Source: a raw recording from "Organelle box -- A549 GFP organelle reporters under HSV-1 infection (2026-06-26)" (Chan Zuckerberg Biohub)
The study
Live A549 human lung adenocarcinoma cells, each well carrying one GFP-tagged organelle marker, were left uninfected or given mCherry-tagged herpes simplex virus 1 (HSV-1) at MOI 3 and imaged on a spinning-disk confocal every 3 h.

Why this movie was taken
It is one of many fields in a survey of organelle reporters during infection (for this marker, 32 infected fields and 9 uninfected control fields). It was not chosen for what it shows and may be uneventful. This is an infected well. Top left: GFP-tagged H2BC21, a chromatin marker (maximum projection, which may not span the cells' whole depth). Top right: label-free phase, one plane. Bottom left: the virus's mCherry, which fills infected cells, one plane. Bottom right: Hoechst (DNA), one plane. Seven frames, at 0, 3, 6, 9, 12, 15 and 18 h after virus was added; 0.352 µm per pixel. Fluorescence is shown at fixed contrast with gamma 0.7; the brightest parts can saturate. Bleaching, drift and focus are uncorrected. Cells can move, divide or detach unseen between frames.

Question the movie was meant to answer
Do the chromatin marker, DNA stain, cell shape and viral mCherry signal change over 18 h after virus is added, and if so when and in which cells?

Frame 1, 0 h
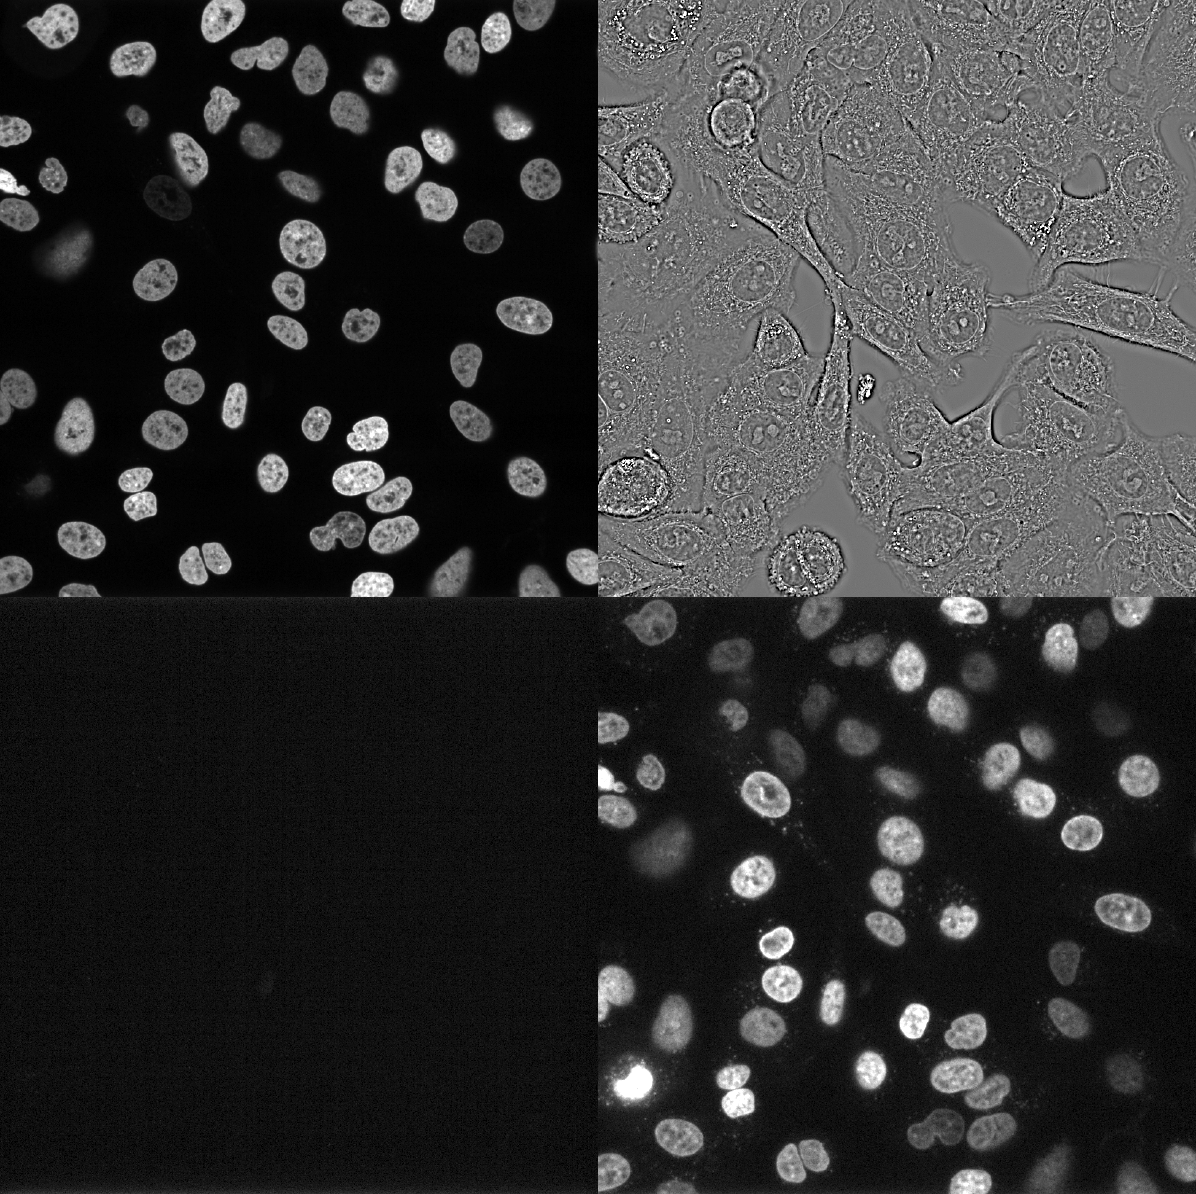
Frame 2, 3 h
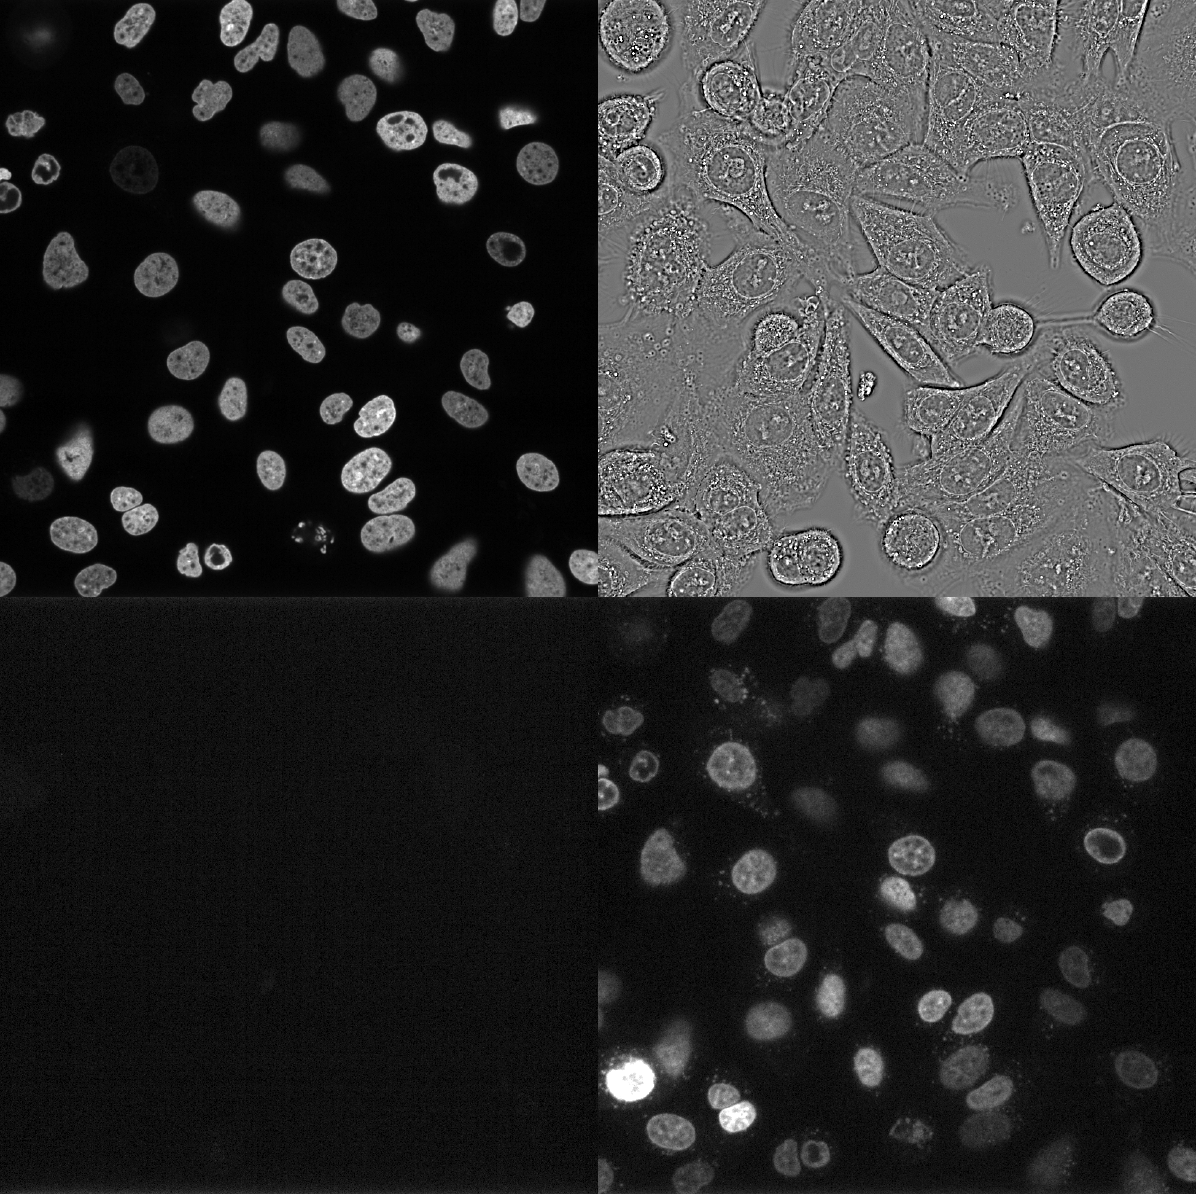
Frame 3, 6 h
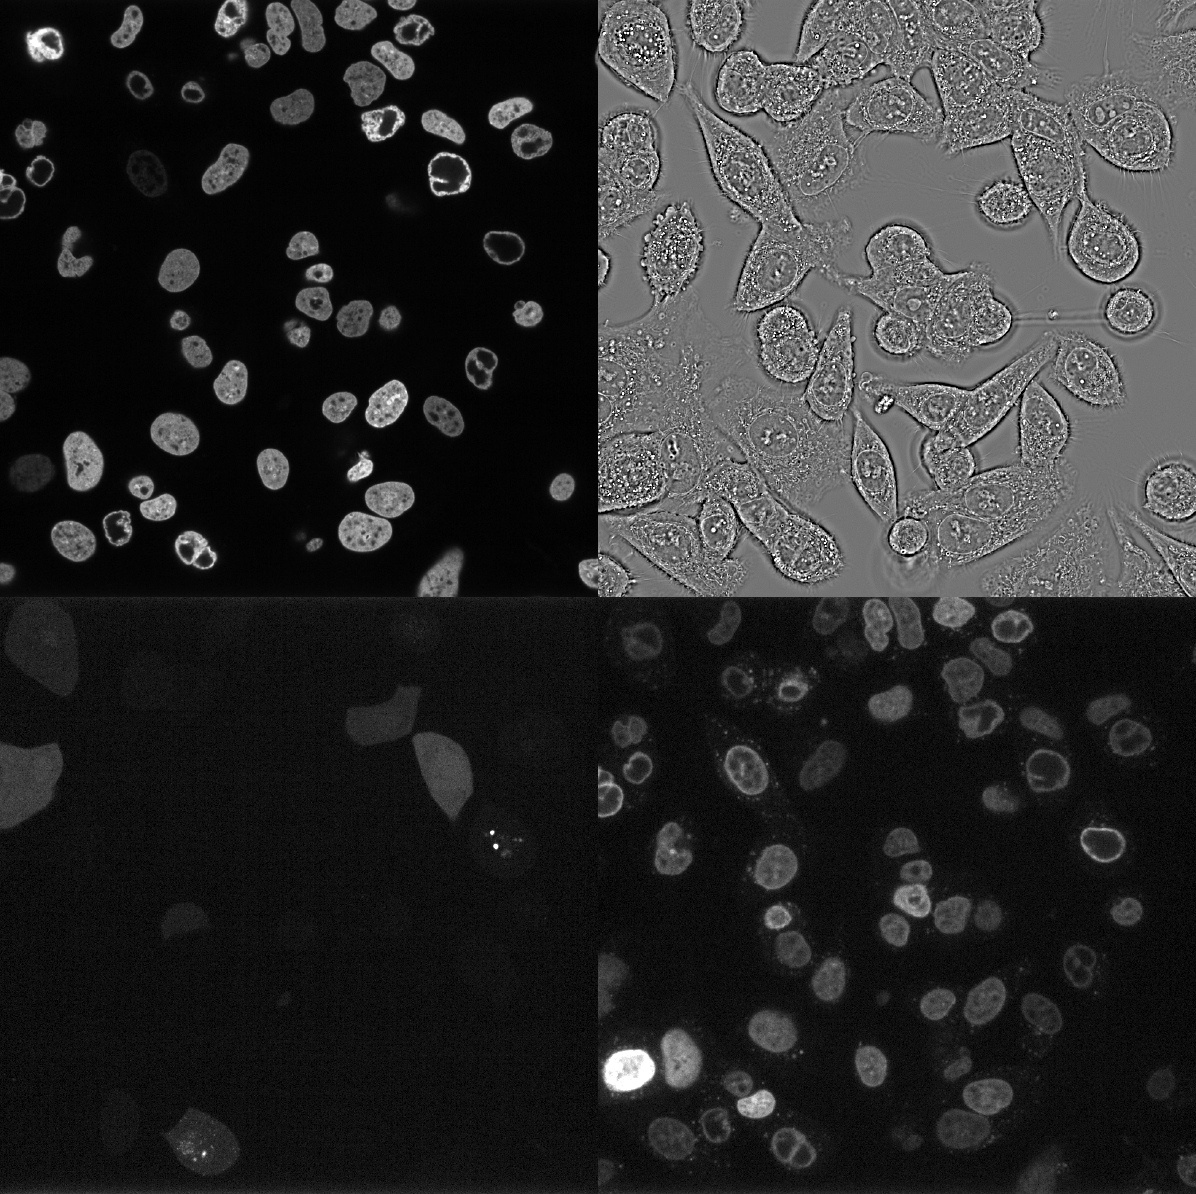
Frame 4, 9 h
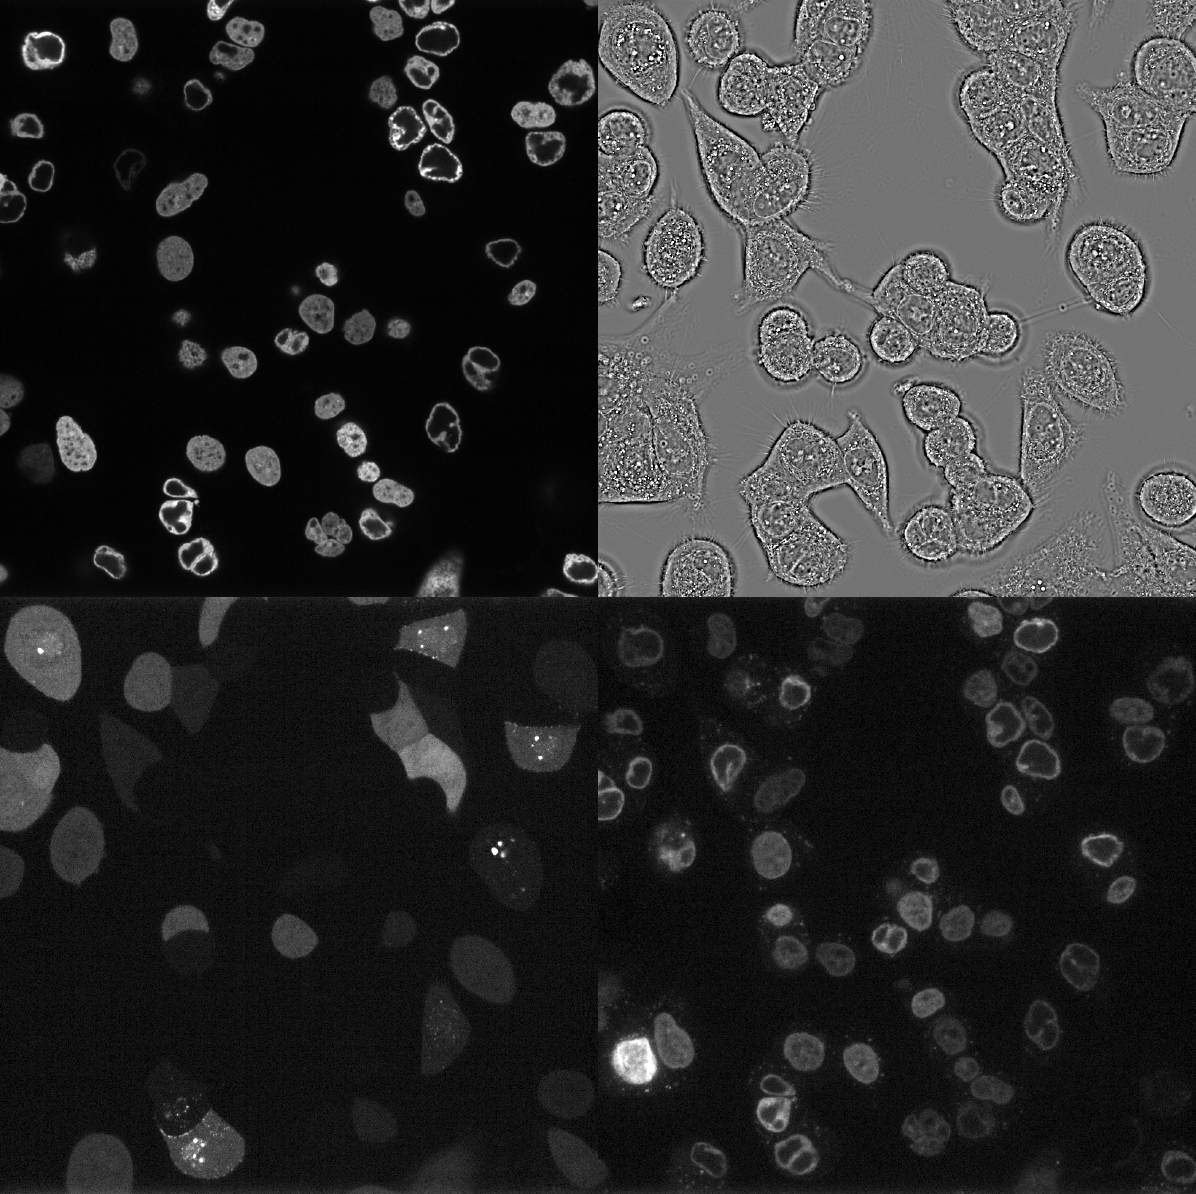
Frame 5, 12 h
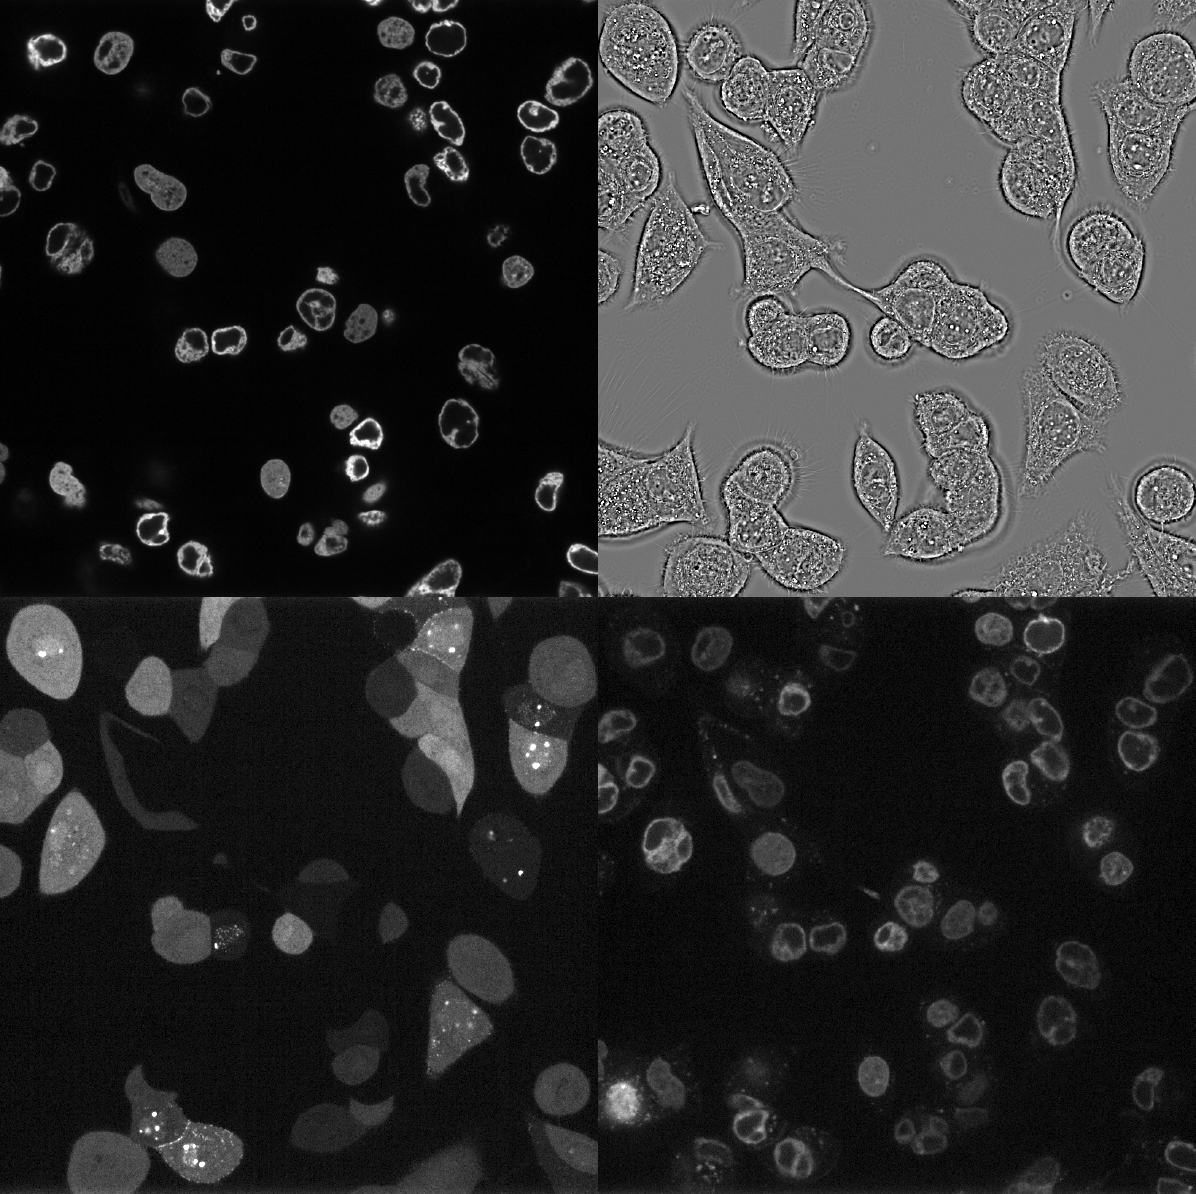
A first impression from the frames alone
Two nuclei in what looks like one cell hollow out of step. Seen: at 3 h one of two touching nuclei has an H2B-poor interior while its partner is still mottled. By 6 h a hollow nucleus with a strand or septum occupies the site. Inference: if the nuclei share one cytoplasm, the delay is set nucleus by nucleus, for example by which nucleus received viral genomes or lets them start replicating, and not by the cell's overall state. Such a cell is a built-in control for cytoplasmic variation. Unseen cytokinesis could instead make these two separate cells.

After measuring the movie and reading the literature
Two neighbouring nuclei hollow at different times
In herpes-infected human lung cells one of two touching nuclei emptied its centre before the other, but whether the two shared one cell at that moment cannot be told; one other pair, in a different field, stayed unequal for nine hours inside what looks like one cell.

First, what could not be shown: nothing here proves that the two index nuclei shared one cytoplasm at 3 h. No membrane marker or 3D phase stack was available, and the one test possible, mCherry in the cytoplasm on each side, did not separate from background: the difference depended on how far from the nuclei it was measured and was almost as large at 0 h.

The observation itself is sound, for one pair. At 3 h one of two adjacent nuclei is hollow and the other filled, in the GFP projection and in single-plane Hoechst. At 6 h both are hollow and pressed together; the reported septum is probably their shared border.

Two cells at different stages that became one compartment by 6 h is slightly favoured. mCherry at 3 h is in the hollow nucleus and not in the other, phase is waisted, and at 6 h mCherry is seamless within the cell but steps sharply at a neighbour. But mCherry is often nuclear-enriched here, so retention in the infected nucleus could look the same. A binucleate cell remains about 40% likely.

C_2_1, another field of the same well, has a similar merger and the better test of nucleus-level control. A mitotic cell gives two daughters with separate outlines at 6 h, then one outline with flat mCherry from 9 to 18 h. One nucleus is hollow throughout; the other is still largely filled at 18 h (core/rim 0.36 against 0.03). That is 1 of 3 clear two-nucleus compartments at 12 h; the other two are both hollow. Against a strong reading: the difference probably began while the daughters had separate outlines, the filled nucleus left mitosis misshapen, its index was falling (0.66 to 0.36), and its cytoplasmic continuity is inferred.

A further caution: two nuclei in the main movie that were single at 3 h became part hollow and part filled, with a septum. Hollowing is patchy within a nucleus, so the nucleus need not be the deciding unit, and septate objects need not be two nuclei.

Widespread hollowing is absent from two uninfected fields. Asynchrony between cells and H2B marginalisation are known. I found no paper comparing two nuclei in one HSV-1-infected cell, but ten searches cannot establish novelty. Viral genome delivery or replication onset as the cause is untested. The archive's 3D stacks across all 32 infected fields would be the next step.

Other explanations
(1) Index pair truly binucleate at 3 h with nuclei out of step: about 0.4. For: single rounded outline, failed cytoplasm test leaves it open, seamless mCherry at 6 h. Against: waisted outline, no mCherry in the left nucleus although filled nuclei elsewhere usually hold about as much as the cytoplasm (0.77-1.84). (2) Hidden cavity in the left nucleus at another depth, or another cell at 6 h: under 0.05 together; projection and plane agree, and the pair is isolated. (3) Hollowing is patchy even inside one nucleus: two main-movie nuclei, each single at 0-3 h, became septate with an empty part beside a chromatin-filled part up to 18 h. This does not explain the two separate nuclei at 3 h, but it counts against treating the whole nucleus as the deciding unit and may apply to septate objects at 6 h. (4) C_2_1 discordant sisters: misshapen, fragmented nucleus after mitosis, so intrinsically poor host (about 0.35); two overlapping cells of equal mCherry (about 0.15); the right sister already had a cavity at 6 h when outlines were separate, so the difference may have arisen before any sharing.

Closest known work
Nearest opened: PMC6832731 (keyword passages). Same: live H2B pushed to the nuclear edge as one replication compartment enlarges. Left as new: only the comparison of two nuclei within one compartment; its passages contain nothing on binucleate cells. PMC7948757 (opened): infection progresses asynchronously between individual cells, which covers the two-cell reading. PMC5138200 (opened by keyword; abstract): a limited number of genomes starts expression per cell, a possible cause; it cites Kobiler 2011 (PMC3269066, not openable). PMC6570482, PMC5378911, PMC12818678 (opened, no match for binucleate or multinucleate). PMC10892784 and PMC13556964 (not opened, abstracts): HSV-1 cell fusion is known.

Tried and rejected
Cytoplasmic mCherry partition at 3 h: first looked suggestive, failed same-row and 0 h controls. First pair count used numpy booleans that act as OR; redone in a check. Segmentation merges septate pairs, so counts are approximate. 12 h pairs with matched mCherry: 22 of 48, but many show seams, are parts of one nucleus, or are cut by the edge. Main-movie objects at (250,72) and (371,480) looked like discordant nuclei in one cell but each was a single nucleus at 3 h. B_2_6 3 h pair rejected: mCherry seam. B_2_11 6 h pair ambiguous. Repeated frames excluded by frame differences of 15-22 grey levels. Projection: GFP is a projection, but single-plane Hoechst shows the same discordance, so projection did not create it; 3 h sampling could hide division, fusion and order of events.

